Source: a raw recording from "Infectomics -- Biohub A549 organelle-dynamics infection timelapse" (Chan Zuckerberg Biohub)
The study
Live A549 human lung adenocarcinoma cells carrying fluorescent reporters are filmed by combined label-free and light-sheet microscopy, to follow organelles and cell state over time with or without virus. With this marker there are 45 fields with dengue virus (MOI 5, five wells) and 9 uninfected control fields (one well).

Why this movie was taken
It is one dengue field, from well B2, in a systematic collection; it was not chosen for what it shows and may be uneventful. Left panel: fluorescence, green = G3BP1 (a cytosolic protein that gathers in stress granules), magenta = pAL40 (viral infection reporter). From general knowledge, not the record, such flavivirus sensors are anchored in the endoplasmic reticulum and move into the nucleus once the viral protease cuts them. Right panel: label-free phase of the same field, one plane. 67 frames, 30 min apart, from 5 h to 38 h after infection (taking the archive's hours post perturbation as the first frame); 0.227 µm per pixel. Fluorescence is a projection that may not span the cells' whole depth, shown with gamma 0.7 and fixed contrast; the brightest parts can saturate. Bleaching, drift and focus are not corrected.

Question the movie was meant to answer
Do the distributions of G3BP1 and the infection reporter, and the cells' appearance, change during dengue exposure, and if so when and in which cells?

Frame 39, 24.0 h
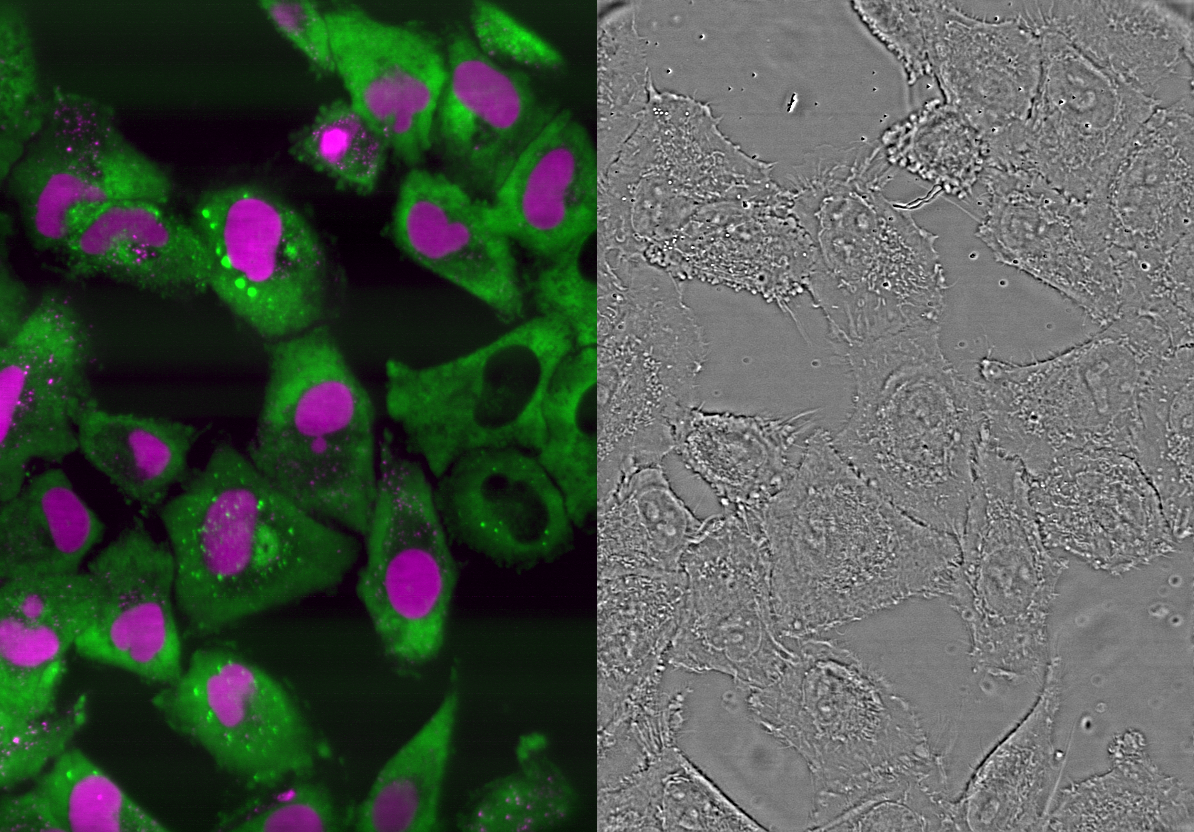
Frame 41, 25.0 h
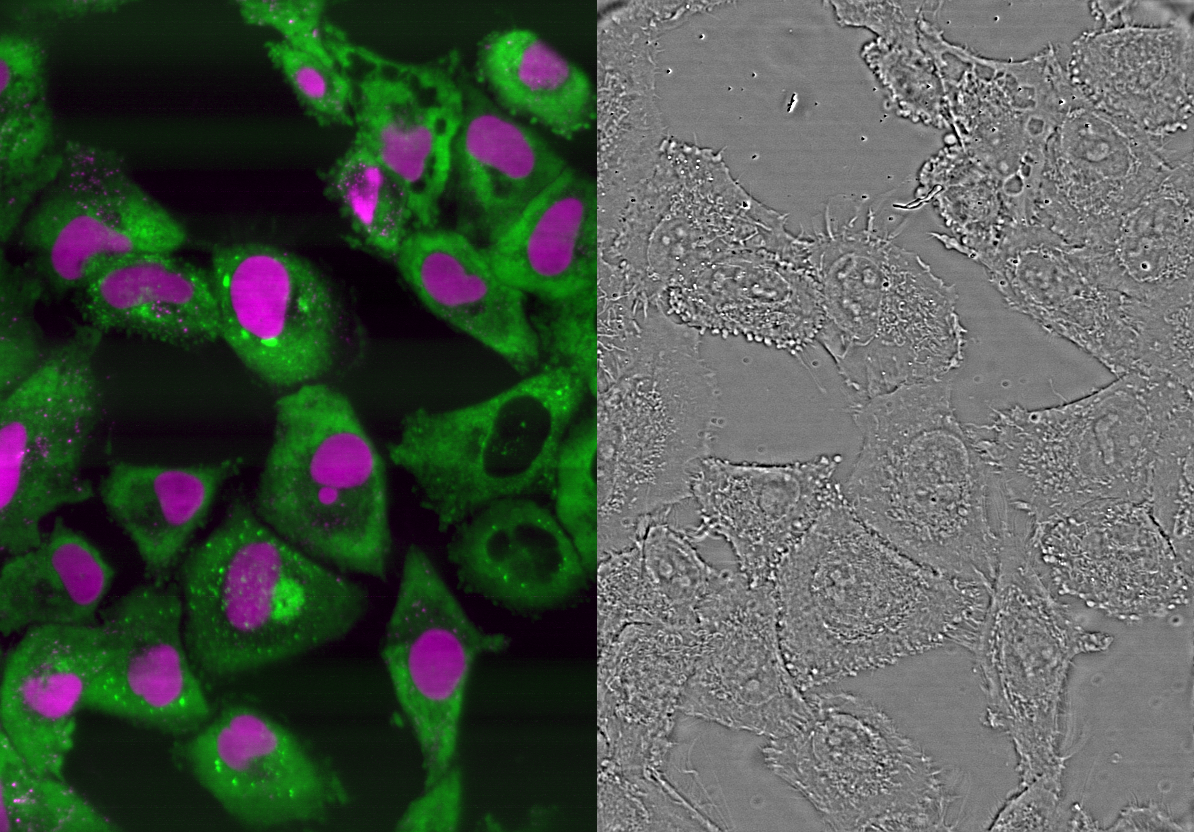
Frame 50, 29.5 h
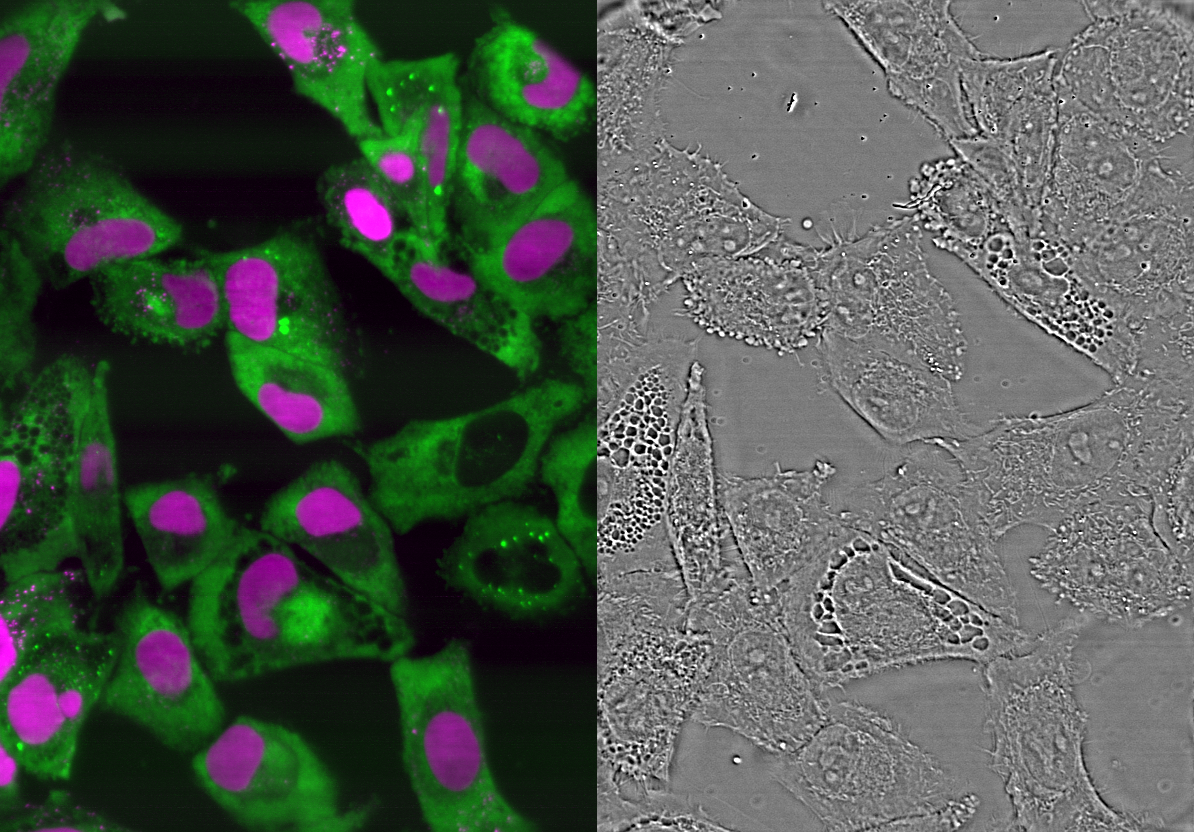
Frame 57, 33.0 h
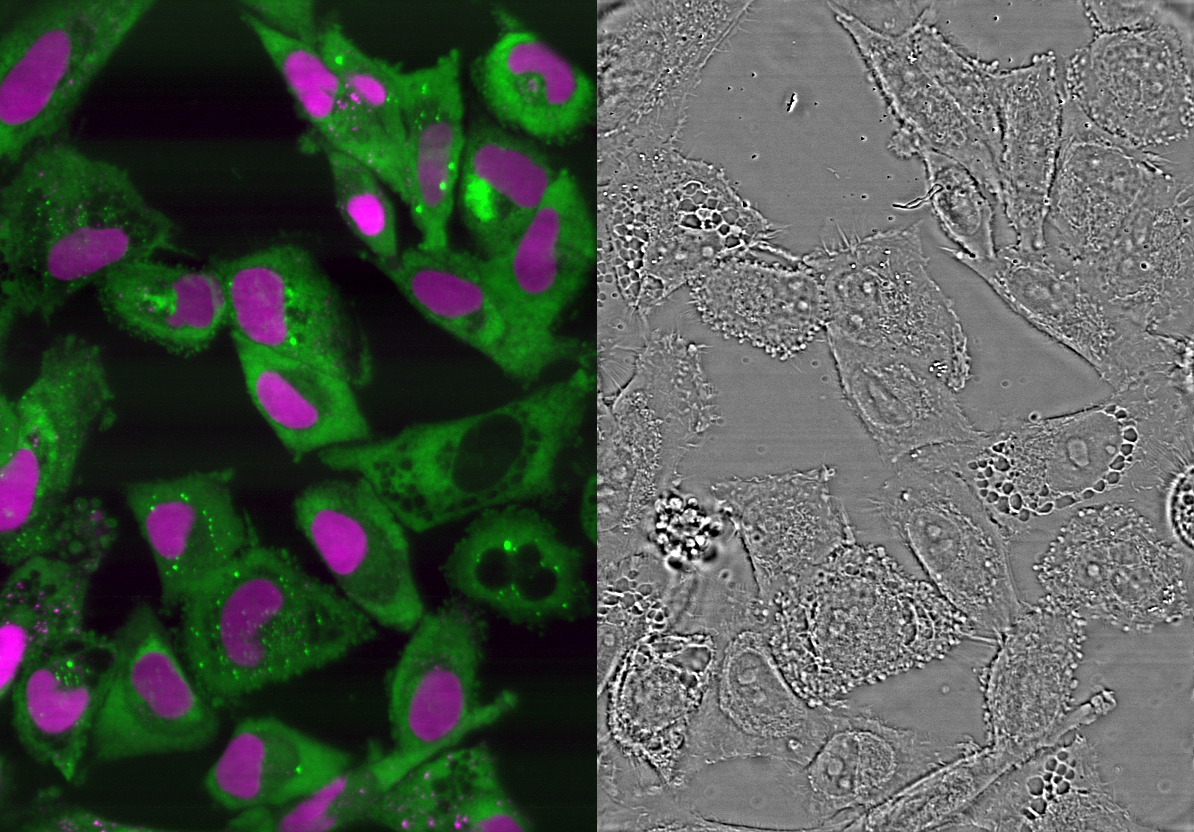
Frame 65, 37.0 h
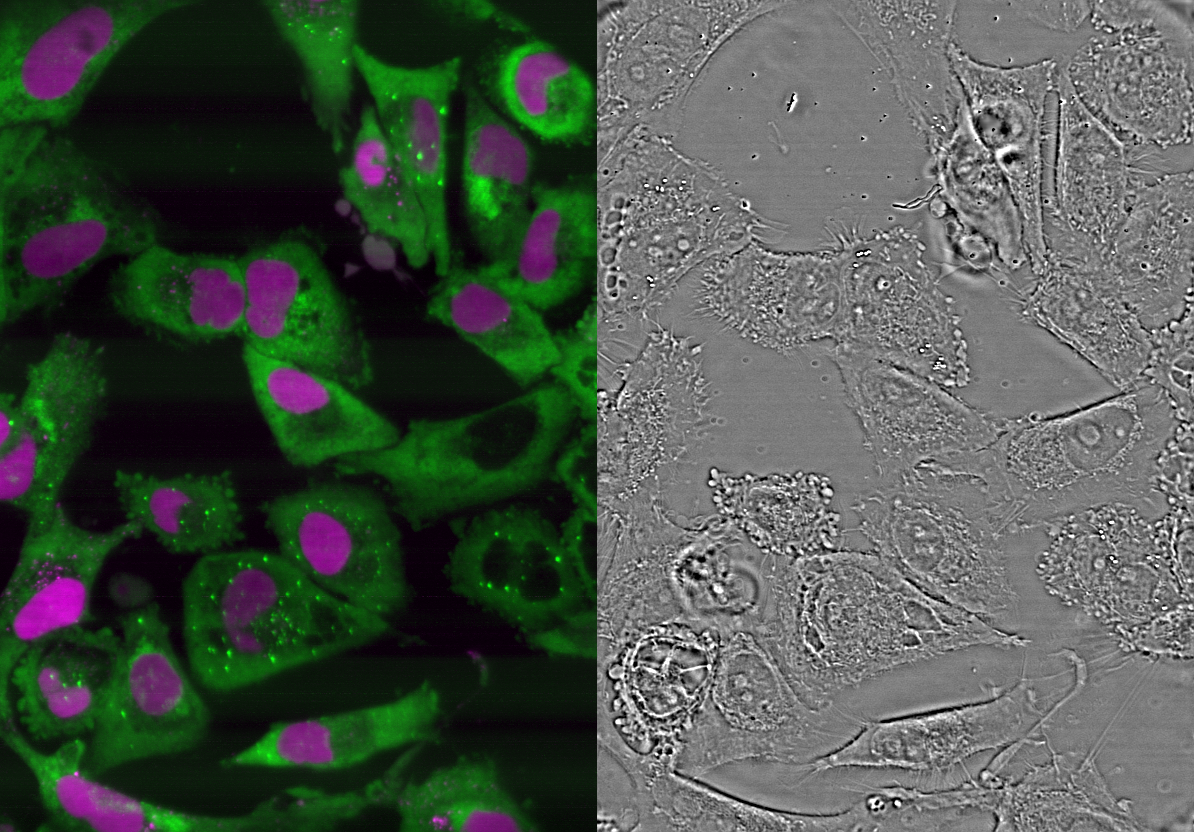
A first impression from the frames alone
Reversible vacuolation travels from cell to cell, often with a beaded row of vacuoles along the margin. Frames: individual cells fill with large G3BP1-free vacuoles and many clear them within roughly 0.5-3 h, at different times from 25 to 34 h. Vacuoles can line up in a single peripheral row, as in the cell below the ring-bearing cell at 31 h and the upper G3BP1-rich cell at 32-33 h. Nuclei are usually retained. The notes report none in sampled controls. Rapid recovery is unlike terminal paraptosis-like vacuolation. Inference: a pulse of ER dilation, macropinosome swelling or endosomal PIKfyve-like failure, each cell reaching a threshold on its own clock. The first case coincides with a plate shift, so a physical trigger could have contributed.

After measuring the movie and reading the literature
Dengue-exposed cells briefly fill with vacuoles, then clear
In four dengue-exposed fields, lung cells filled with large clear bubbles late after infection, and in 13 of 21 episodes followed by eye the bubbles vanished within about one to four hours without the cell dying at that moment; nothing clearly similar was seen in two uninfected fields from one well.

What cannot be tested here comes first: there is no organelle marker, inhibitor, mock inoculum or second control well, and I did not align onsets to sensor activation or follow every cell to the end. Cause, compartment and survival are therefore open.

What is seen is firm. Late in dengue exposure, A549 cells fill with clear vacuoles outlined in phase and matching holes in G3BP1. Of 21 episodes followed by eye in four wells, 13 cleared in about 1-4 h, 3 ended in rounding or blebbing, 2 lasted longer and 3 were unclear. The count is unblinded and not exhaustive. In several cells small vacuoles became fewer and larger before collapsing; one cell went from full to clear between 33.0 and 33.5 h. Beaded rows mark the boundary between endoplasm and lamella, not the cell margin. Onsets are asynchronous; spread from cell to cell was not tested.

Vacuolation appeared in 4 of 4 dengue movies and clearly in 0 of 2 control movies, both from one well. The classifier agrees for main, B1 and A2 (means 320, 364 and 95 µm2, controls 0 and 15), but A3 is weak: mean 52, maximum 152 against 144 in one control.

Clearing is not the same as recovery. The cell with the G3BP1 body became granular and blebbed after its large vacuoles went, an A2 cell at about the place of a cleared one was rounded hours later, and late rounding is common in A2, A3 and B1.

The stage shifted at f40-43 and jittered at f48-53, in controls too. Vacuoles in B1 and A3 preceded the shift, so handling is not the sole cause, but the second jitter overlaps the peak in two fields and a contributing trigger is possible. A single phase plane could make vacuoles seem to vanish; simultaneous loss of G3BP1 holes argues against that, within the limits of the projection and 30-min sampling.

Of 6 vacuolated cells examined, 5 had nuclear reporter and 1 had none detectable; none showed reporter on vacuole walls. ER cisternae and endolysosomes or macropinosomes remain close rivals. G3BP1-body loss coincided with clearing in one cell, and three others kept theirs.

The record reports no results. Dengue vacuolation is known and presumed ER-derived (PMC5342458); Zika vacuolation is described as leading to death; transient vacuolation is known for BK polyomavirus. What is left as new is clearing within hours in single dengue-exposed cells, not found in a limited open-access search.

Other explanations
1. Swollen endolysosomes or macropinosomes, about 40%. For: round fluid vacuoles, coarsening, quick reversal, like transient osmotic vacuolation of acidic organelles. Against: some vacuoles moulded to the nucleus. No marker, so unresolved.
2. Plate handling as sole cause, under 10%. For: shift of roughly 8-13 µm at f40-43, jitter at f48-53 that overlaps the peak in main and B1; onsets in main and A2 begin at the shift. Against: controls shifted too without clear vacuoles; vacuoles in B1 at f33 and A3 at f39 precede the first measured shift there (f40 and f41). Handling as a trigger in sensitised cells: about 30%, not excluded.
3. An early or abortive phase of vacuolating death, about 35%, overlapping with the best account. For: 3 of 21 episodes end in rounding or blebbing, and late rounding is common in A2, A3 and B1. Against: 13 of 21 clear first.
4. Focus, phase or projection artefact, under 2% for the vacuoles. Phase is a single plane, so vacuoles could leave focus and seem to clear, and the fluorescence projection may omit depth. But holes appear and vanish together in both channels where compared. Fine vacuoles could still be hidden.
5. Lipid droplets, under 3%: vacuoles are up to several µm, polygonal, and can vanish in 30 min.

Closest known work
Nearest opened: PMC5342458 (passages), review. Lists dengue and West Nile as inducing vacuoles 'presumably from the ER', mechanism unknown; separates transient (osmotic, acidic organelles) from irreversible vacuolation, under which it places infected cells generally, though it also notes a transient SV40 phase. Same: dengue causes vacuoles. Left as new: in live single cells, dengue-exposed vacuoles can clear within hours (13 of 21 episodes).
PMC6971992 (passages): Zika review citing Monel et al. 2017: ER-derived vacuoles by time-lapse and EM, PI3K/Akt-dependent, ending in paraptosis-like death. Differs: Zika, terminal. The Monel paper was not found by search or opened.
PMC9555206 (passages): Zika neural progenitors, 217 of 247 infected cells vacuole-positive. Differs: virus, cell type, no clearing in the passages read.
PMC11581322 (passages): BK polyomavirus, transient endo/lysosomal vacuoles, bafilomycin-sensitive. Same: transient, subset of cells. Differs: uptake effect of a DNA virus at very high dose.
PMC8121593 (opening only): monocytes vacuolate in dengue-exposed blood.
PMC3966871 (opening only): dengue A549 proteomics; no vacuolation in what was shown.

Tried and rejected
- G3BP1-hole detector: failed; it fired on gaps between cells and one control scored as high as dengue fields. No conclusion drawn from it.
- First random forest gave no output. The second under-detects coarse vacuoles and does not separate A3 from control A1_002001 by maximum.
- Plate shift as sole cause: rejected on earlier onsets and shifted controls; as contributor: not excluded.
- Reporter on vacuole walls: looked for in 6 cells, not seen.
- G3BP1 body dissolving as vacuoles clear: 1 cell for (0.605 to 0.241 between f54 and f55 while puncta rose 0.20 to 0.37); 3 other cells with a perinuclear accumulation kept it (main right neighbour, A2, A3). Rejected as a general link.
- Not done and no longer possible in this session: blinded counts, spatial-spread test, tracking every cleared cell to the last frame, alignment to sensor onset, opening B3 or another control.

